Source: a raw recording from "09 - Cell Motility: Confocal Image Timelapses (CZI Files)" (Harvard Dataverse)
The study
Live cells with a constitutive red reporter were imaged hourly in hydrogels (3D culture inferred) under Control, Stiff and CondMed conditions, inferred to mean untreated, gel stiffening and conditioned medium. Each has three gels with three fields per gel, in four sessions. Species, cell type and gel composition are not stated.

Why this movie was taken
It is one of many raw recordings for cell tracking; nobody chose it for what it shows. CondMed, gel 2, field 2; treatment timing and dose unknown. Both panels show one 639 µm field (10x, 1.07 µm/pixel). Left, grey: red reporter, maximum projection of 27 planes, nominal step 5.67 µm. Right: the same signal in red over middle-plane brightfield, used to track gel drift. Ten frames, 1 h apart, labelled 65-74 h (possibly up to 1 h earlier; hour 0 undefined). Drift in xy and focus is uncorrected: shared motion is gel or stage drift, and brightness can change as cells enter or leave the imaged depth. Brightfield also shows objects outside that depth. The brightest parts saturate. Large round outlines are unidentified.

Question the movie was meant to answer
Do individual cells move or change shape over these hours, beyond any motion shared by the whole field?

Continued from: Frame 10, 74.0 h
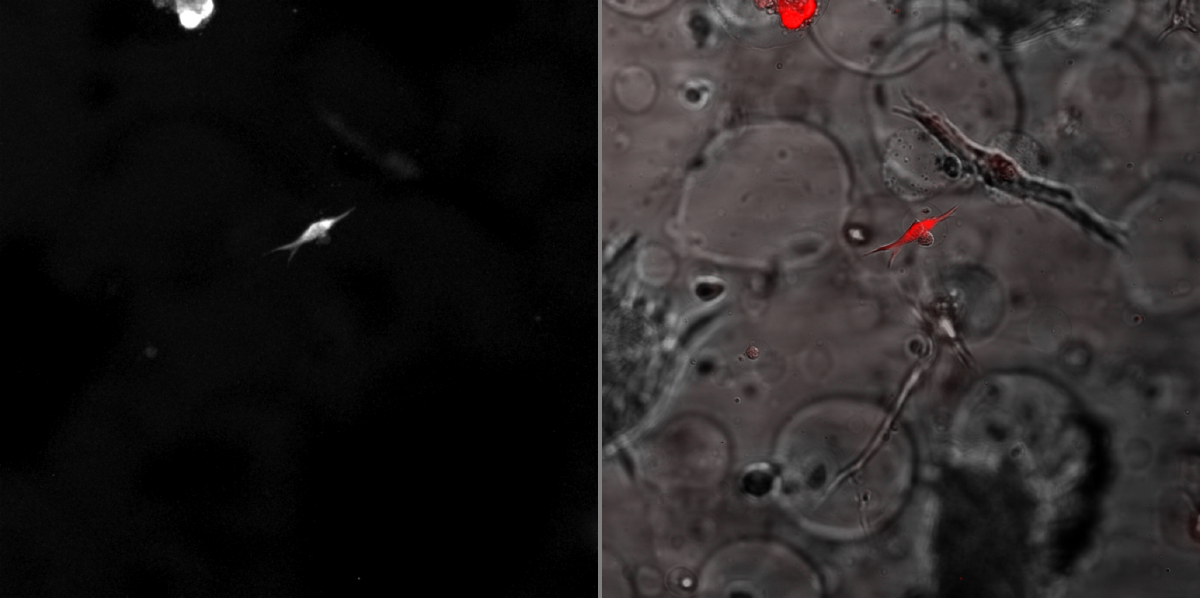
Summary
Cells in this probably 3D gel show three behaviours: anchorage through long processes, loose movement of a rounded body, and growth and retraction of an unlabelled process. From 65 to 74 h the gel drifts roughly 60 µm, mostly before 68 h. The long cell and the small spindle ride with it, consistent with lasting adhesions and balanced tension. The spindle keeps its forked end; its outer branch probably shortened by 8-10 µm around 69 h and regained that length at 70 h.

The large rounded, granular cell, or possibly cluster, moves beyond the drift from 66 h. It shifts sideways at 67 h, advances across its round outline at 68 h, turns sideways at 69 h, reverses at 70 h, turns back at 71 h, slows at 72 h and nearly stops by 73-74 h. Rolling or blebbing in a loose space fits better than sustained crawling. At the field edge, an unlabelled process extends about 60 µm between 66 and 71 h, then loses about 30 µm in one hour and does not regrow. A long unlabelled strand vanishes between 66 and 67 h. The long cell's tail and another unlabelled cell's short process change at their tips together, so changing focus could explain most of that. No untreated field is shown, so none of this can be credited to conditioned medium.

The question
The movie answers partly. One labelled body, the large rounded one, clearly moves beyond the shared drift, by roughly 10-40 µm in its active hours. Frames 67-71 h show this best, because the outline around it moves only with the gel; at 73-74 h it nearly stops. It also changes outline, though the field edge crops it, so its full shape and path are unknown, and active migration is not proven.

The spindle and long cell do not migrate detectably from 65 to 74 h. The spindle's branch changes by about 10 µm; the long cell's tail changes by up to 20 µm, partly through focus. The strongest shape change is in an unlabelled cell: the edge process grows at about 12 µm/h from 66 to 71 h and shortens at 72 h. It is out of focus, and tracking the red reporter alone would miss it. Hourly sampling could miss brief probing.

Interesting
1. The long cell and compact body lose reporter signal while still visible in brightfield, as the spindle brightens (65, 70, 74 h). This could mean reporter loss, leakage from dying cells or bleaching, but opposite trends, the long cell's blurred signal and its softening brightfield detail favour a depth shift. Background also rises from 71 h, here and in other fields including an untreated one, so late brightening is partly an imaging effect. Confidence in biological loss is low. Per-cell intensity in the raw z-stacks, plus a viability dye, would test it.

2. Reporter-containing granules beside the long cell give way to one or two compact, dark round bodies (65, 70, 74 h). Most of the granular signal fades gradually, but one bright spot persists to 71 h and is gone at 72 h. Blebs or fragments may have merged, ruptured, dispersed or been engulfed. Confidence is moderate for the change and low for the cause. Membrane and annexin V labels with frequent z-stacks would help.

3. The rounded cell's reversals and pause near a boundary suggest confinement. Confidence is moderate for confinement and low for mechanism. Actin and nuclear labels, matrix beads and imaging every few minutes could separate blebbing from rolling, and myosin inhibition could test whether contractility drives it.

4. The edge process grows slowly and then shortens abruptly (66, 71, 72 h). Slow adhesion-dependent outgrowth followed by release could explain this; a tilted process passing through focus is the main alternative. Confidence is moderate for real movement and low for the mechanism. Brightfield stacks every few minutes with an actin label would test it.

